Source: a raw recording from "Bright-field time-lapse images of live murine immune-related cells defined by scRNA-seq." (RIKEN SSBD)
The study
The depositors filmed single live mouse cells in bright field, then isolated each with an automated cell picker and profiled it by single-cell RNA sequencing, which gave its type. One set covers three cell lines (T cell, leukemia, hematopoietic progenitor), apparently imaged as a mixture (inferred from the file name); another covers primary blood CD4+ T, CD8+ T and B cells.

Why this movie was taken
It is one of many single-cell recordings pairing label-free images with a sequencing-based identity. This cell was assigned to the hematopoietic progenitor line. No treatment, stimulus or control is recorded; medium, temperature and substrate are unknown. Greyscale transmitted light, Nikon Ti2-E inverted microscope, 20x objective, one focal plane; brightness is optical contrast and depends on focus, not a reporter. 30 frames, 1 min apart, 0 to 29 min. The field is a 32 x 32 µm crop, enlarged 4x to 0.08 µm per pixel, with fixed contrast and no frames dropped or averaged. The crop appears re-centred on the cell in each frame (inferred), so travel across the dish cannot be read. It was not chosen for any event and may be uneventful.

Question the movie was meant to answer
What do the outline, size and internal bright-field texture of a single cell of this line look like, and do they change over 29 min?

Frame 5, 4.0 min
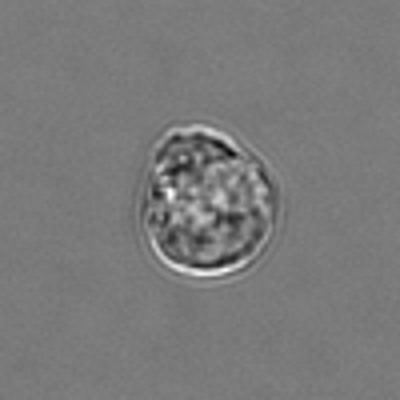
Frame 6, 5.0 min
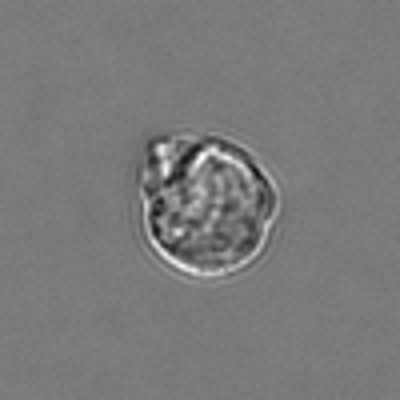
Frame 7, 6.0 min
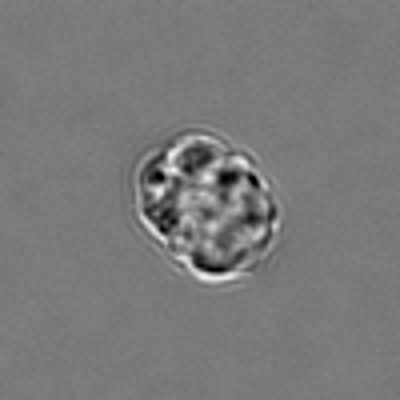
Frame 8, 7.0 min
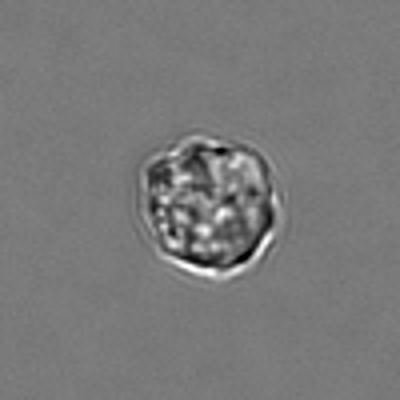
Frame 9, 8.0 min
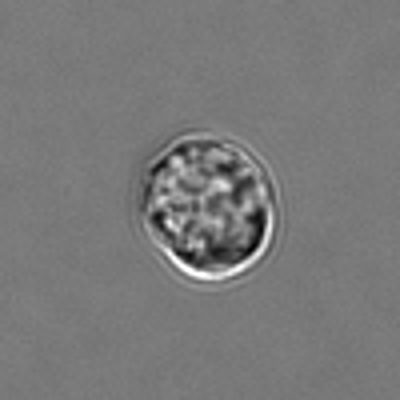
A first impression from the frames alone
The bulge may circle the cell in two bouts of opposite sense, each at roughly 40° per minute. Frames show: from 2 to 5 min the main lobe or crescent lies on successive stretches of edge in one rotational sense (side lobe, next shoulder, top cap, then a crescent ending farther round). From 14 to 19 min the main bulge shifts in the opposite sense through roughly half a turn: crescent at one pole, crescent on the next flank, granular lobe, dark-lined corner, broad cap, tall cap. The notes treated only 14 to 17 min as possible circling and did not compare bouts. Established knowledge: circus movements, in which a bleb peels membrane at its front while cortex rebuilds behind, are known in other cells. Inference: this would be a travelling bleb that can reverse handedness, suggesting a self-propagating cortical state without fixed chirality. Caveats: angles are by-eye estimates, several bulges coexist in some frames, one-minute sampling can alias speed and direction, and in-plane turning of the cell could mimic travel, although the granule pattern does not clearly turn with it.

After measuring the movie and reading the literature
Shifting cell bulges, but no demonstrated circling
A single blood-progenitor cell keeps pushing out and pulling back bulges at many places on its edge, but once-a-minute pictures do not show that one bulge circles the cell first one way and then the other.

The test that came out against the claim comes first: 0 of 2 claimed bouts, in one cell, contains a travelling bulge above chance, and the claimed pattern was seen in 0 of 5 other movies. Fast imaging and membrane or actin labels, which the mechanism needs, do not exist in this dataset.

What is seen is a restless progenitor-line cell. Its rounded body, 5-6 um in radius, throws out lobes and crescents up to 3 um high and rounds up again. All 30 frames hold at least two bulges. The first reader proposed that one bulge circles one way at 2-5 min and the other way at 14-19 min, at about 40 degrees per minute.

I outlined the cell by two methods. In the first bout the largest bulge moves clockwise from 195 to about 115 degrees, then slips back; at 5 min the old lobe persists beside a new crescent. In the second, one outline gives 288, 177, 333, 54, 54, 84 degrees, and the other also backtracks. Ridge scores at the claimed sense and speed match random frames: p=0.38 and 0.37 for the first bout, 0.75 and 0.16 for the second. The test detected 91-100% of imposed 1.2 um travellers in windows of these lengths, 66-89% with jitter, but only 23-71% at 0.6 um. If any bulge may be followed, every shuffled movie yields opposite bouts.

Some results go the other way. The unclaimed window 1-4 min runs clockwise through 132 degrees (p=0.056 and 0.019, chosen afterwards), and successive outlines resemble each other slightly more than shuffled (p=0.043). One brief real shift is therefore possible, about 17%. A knob on another progenitor cell shows one-way drift (p=0.04 and 0.02), mostly in jumps between rests.

Rigid turning of the cell was not found, though its texture changes too fast to exclude rolling. One focal plane hides bulges above and below, and one-minute sampling can invent a sense and speed; re-centring does not matter, because angles are taken about the cell's own centre.

The record has no paper. The nearest opened work, travelling curvature waves in non-adherent Dictyostelium filmed every 4 s, shows clear ridges; a wave that fast would circle this cell in about a minute and be aliased here (inference). Most likely, about 75%, short-lived bulges form at several sites. Whether they are blebs or actin protrusions is untested. Reversal of handedness is not established.

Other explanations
1. One short true clockwise shift at about 1-4 min, perhaps with a partial counter-clockwise drift at 16-19 min, without circling. For: both outlines give the same net sense; 1-4 min p=0.056 / 0.019. Against: window chosen afterwards; three-step runs occur in 47-56% of shuffles; 16-19 min p=0.37 / 0.098. About 17%.

2. Travelling, reversible circus-type bleb. For: ordered look by eye. Against: 0 of 2 bouts passes; steps range from backward to 160 degrees. A fast wave aliased by 1-min sampling, or a bulge of 0.6 um or less (power 23-71%), is not excluded. About 5%.

3. Rolling or turning of the whole cell as sole cause. Control 40-degree turn recovered (score 0.998); here scores are 0.27-0.49 against a null mean of 0.36, at scattered angles. No rigid in-plane turn found, but texture decorrelates, so out-of-plane rolling is untestable. About 3% alone.

4. Focus, fringe and outline artefact. Fringe polarity flips in frames 15 and 26, and the peak angle differs by over 70 degrees between outlines in 7 of 30 frames, including frame 15, the start of bout 2. It degrades tracking but does not create the large lobes.

5. Excerpting. The depositors' crop, re-centred per frame (inferred), removes translation, and any rotation of view cannot be checked; angles were measured about the cell's own centre, so shifts of the crop do not matter. One focal plane shows only bulges at the silhouette: a bulge passing above or below would vanish and reappear elsewhere. The 1-min sampling can create false sense and speed.

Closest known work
Nearest: PMC3305346 (opened, passages): curvature waves travel along the edge of non-adherent Dictyostelium at about 35 um/min, sampled every 4 s. Same: travelling boundary bulges, analysed by edge kymograph. Differs: front to back along alternating sides, clear ridges, another organism, 15 times faster sampling. At that speed a wave would circle this roughly 37 um perimeter in about a minute, so 1-min frames would alias it (inference). What would be left as new is a circling bulge that reverses in a mammalian progenitor, which is not established here; so nothing new is left.

PMC8982894 (opened, passages): periodic contraction waves travel around mouse blastomeres, period 80-150 s. Differs: contraction waves in embryos, well sampled.

PMC3914813 (opened, passages): cites bulges that split and travel laterally in different directions. Differs: lamellipodia of spreading or crawling cells, mainly a model.

PMC7028084 (abstract; term search of the text, no match on circling): blebbing in primary T lymphocytes after partial Arp2/3 loss. Differs: perturbed cells.

PMC3989058 and PMC4632591 (term search only, no circling text): bleb growth and retraction. Circus movements are recalled established knowledge, not found in an opened paper.

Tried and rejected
Centroid-of-excess angle: dominated by opposing bulges, mean step 89 degrees against 91 shuffled, so peak angle was used too. Longest same-sign run: 5 steps, p=0.63. Second outline: median profile agreement r=0.85, same verdict for both bouts. Interior rotation as the cause: not detected. Knob drift in plate1_16 as a repeat: significant 5-step score with both outlines, but a long-lived stalked knob with stationary stretches and no reversal of a circling bout seen. Tight outline alone as a test across movies: not trusted, since it also flags the nearly static leukemia cell.

